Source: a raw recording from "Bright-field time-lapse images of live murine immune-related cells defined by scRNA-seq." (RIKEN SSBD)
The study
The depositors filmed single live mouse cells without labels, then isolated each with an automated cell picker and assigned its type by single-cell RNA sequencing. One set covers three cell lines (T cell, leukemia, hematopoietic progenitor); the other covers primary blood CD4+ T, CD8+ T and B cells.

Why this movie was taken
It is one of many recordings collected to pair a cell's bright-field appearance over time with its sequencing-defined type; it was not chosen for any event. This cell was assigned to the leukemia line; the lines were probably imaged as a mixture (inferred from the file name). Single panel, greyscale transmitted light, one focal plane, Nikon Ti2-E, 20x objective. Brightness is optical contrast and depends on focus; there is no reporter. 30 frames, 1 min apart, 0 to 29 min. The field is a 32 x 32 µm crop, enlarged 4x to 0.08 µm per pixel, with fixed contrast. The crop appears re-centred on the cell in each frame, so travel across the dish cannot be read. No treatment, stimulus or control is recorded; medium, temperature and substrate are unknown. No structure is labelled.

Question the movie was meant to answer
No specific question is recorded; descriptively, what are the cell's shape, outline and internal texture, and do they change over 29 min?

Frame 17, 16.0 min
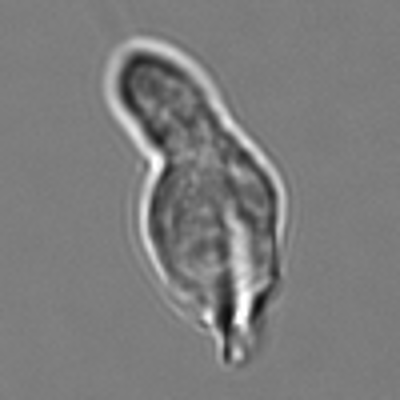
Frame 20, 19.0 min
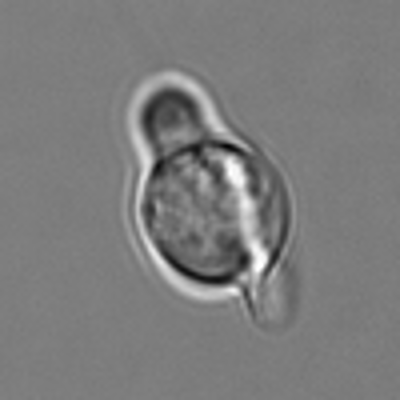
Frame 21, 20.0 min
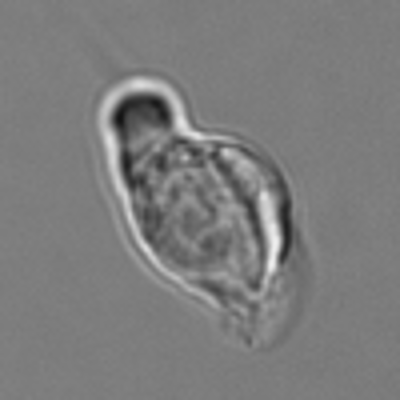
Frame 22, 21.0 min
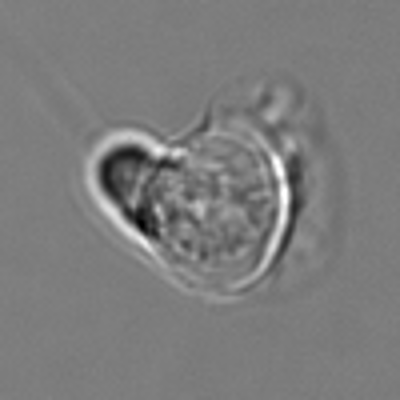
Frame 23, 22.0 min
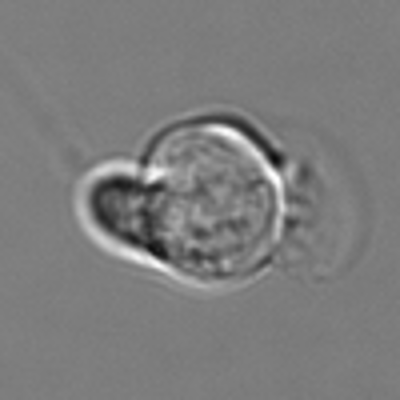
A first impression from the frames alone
The sheet may be an upright fin that sweeps around the cell's long axis, so arm and sheet are two views of it. A dense front spike is continuous with a bright-dark line running back over the body at 16 and 18 min. The line lies near the midline at 18 min, nearer one flank at 19 min, bounds a smooth strip along that flank at 20 min, and is replaced there by a spread lamella at 21 min. This ordered sideways shift would result if a thin sheet standing on the upper surface were seen edge-on and then tipped or rolled toward the flank. The notes favour in-plane folding; rolling of the cell or a sweeping 3D lamella would also explain the quick switching between thin veils and dense arms (1, 5, 9 and 23 min). The crease disappears at 17 min, so continuity is not proven, and a surface groove or separate folds could mimic it.

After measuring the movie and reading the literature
A thin ridge on a leukemia cell's back
In one crawling mouse leukemia cell a narrow bright line crosses the body in four of thirty images and twice runs into a spike at the front, probably a thin membrane sheet standing off the cell as already filmed in 3D in other leukemia cells, but whether one sheet sweeps around the cell is untested because the images are flat and a minute apart.

Untestable here: no focus series, no 3D, no label, and one frame per minute. So the upright geometry is inferred and a sweep by one sheet is not shown.

What is seen, in one polarised leukemia cell: a bright line crosses the body in four of thirty frames and joins a front spike in two of them. It is no noise feature: none of 480 random interior lines is as bright. Its position shifts outward over 18, 19 and 20 min (0.17, 0.41, 0.60 of the half-width), and this holds when the traces are jittered.

Against a sweep: just before, the line moved inward (0.61 to 0.18) and then vanished for a frame. Three positions are in order by chance one time in three. Arms at 1, 5 and 9 min are dark-cored like the tail, unlike the body line, so they need not be the same structure edge-on. No other movie shows an ordered shift (0 of 5, by eye).

What the line is: its cross-section is nearly symmetric (0.00-0.02), against 0.11-0.17 for folds on the flank. My first simulation overstated this test; corrected, a step edge gives 0.22-0.27, a tilted sheet above focus 0.09-0.10, and a ridge above focus or a furrow below it 0.00. About 5% of random lines are equally symmetric. Continuity with a spike favours a ridge over a furrow, but the spike's own contrast is mixed. I put a raised sheet at about 65%. One rolling test, 16 to 17 min, argues against rolling; the other three are inconclusive.

Could the imaging create it? The crop is re-centred, enlarged fourfold and a single plane. Re-centring cannot make a line or move it relative to the body, and the tail's steady contrast excludes a global focus flip. But projection onto one plane can merge separate structures, and 1-min sampling can make successive short-lived sheets look like one moving sheet. The left bias of reversed rims (7 of 30 frames against 0) could reflect the cell or, less likely, slanted light; the cell never turned enough to tell.

One other leukemia movie shows a body streak leading to a spike, and two show out-of-plane folds, all by eye.

The nearest paper I opened, PMC5614560, already shows free-standing sheets on HL-60 cells, born as ridges, travelling over the dorsal surface side to side and living about 60 s. What remains new is only a label-free glimpse in a mouse line. I therefore read the sequence as separate sheets of a known kind, with a single rotating fin unlikely (6-8%).

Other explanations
1. Separate sheets at successive positions. For: line lost in frame 18 and direction reverses; HL-60 sheets live about 60 s, so 1-min frames cannot follow one. Against: the 19-20-21 order is smooth. About 55%; this is a sub-case of the raised-sheet reading.
2. Surface furrow or crease. For: same bright symmetric profile if below focus. Against: runs into a projecting spike in 2 of 4 frames. About 20%.
3. Whole-cell rolling. Tested, mostly inconclusive. Texture beside the line matches from 17 to 18 at 0.76 (null p95 0.64) with about 1.1 um shift while the line vanishes, which is against rolling. But 19 to 20 (0.58, p95 0.59), 20 to 21 (0.48, p95 0.52) and 16 to 17 (0.29, null median 0.41) do not match, and windows may include the outline. About 8%.
4. In-plane gathering of a flat veil into an arm. For: arms in frames 2, 6 and 10 are dark-cored like the tail. This counts against the finder's claim that arm and sheet are generally two views of one fin: 3 of 3 early arms measured lack the bright core of the body line.
5. Internal bundle. Not excluded without a label. About 5%.
6. Focus or illumination artefact. A global focus flip is excluded by the dark tail in 30 of 30 frames. Slanted illumination is not fully excluded as a cause of the left bias, since the cell's left always faces up or right in the image; reversed rims point many ways in plate16_66 and plate4_16, but those are other plates.

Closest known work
Nearest, opened: PMC5614560 (passages), lattice light-sheet imaging of HL-60 leukemia cells on glass and in collagen. Same: thin free-standing sheets that begin as linear ridges, 'travelling across the dorsal surface of the cell, from front to back ... or side to side', mostly never touching glass, living about 60 s; hard to identify in 2D projections. Differs: human cells, fluorescence, true 3D. What is left as new: only a label-free bright-field view in a mouse leukemia line, and an unproven left bias in one cell.
Others: PMC8042924 (opened, keyword passages): untemplated lamellar ruffles, optogenetically induced. PMC3305346 (abstract only): Dictyostelium curvature waves along alternating sides. PMC9090490 (abstract only): T-cell 3D shape oscillations. Guetta-Terrier 2015, fin-like dorsal protrusions on fibroblasts, known only as cited in PMC5614560.

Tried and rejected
- First symmetry comparison (step edge 0.97) was not like for like; redone peak-centred it is 0.22-0.27. The contrast with the line remains but is weaker.
- Lateral kymograph: no clean travelling track.
- Line filter does not separate cells: plate4_16, a granular round cell, has median 26.9.
- Whole-body texture matching cannot test rolling: successive frames 0.386, frames 10 apart 0.387; plate16_66 gives 0.48 against 0.37.
- Tail detection failed in frame 22, so no position is given there.
- Rim reversal was not scored in plate15_56 (two touching cells).
- Tests that cannot be run: focus height, actin content, and sheet identity between frames.

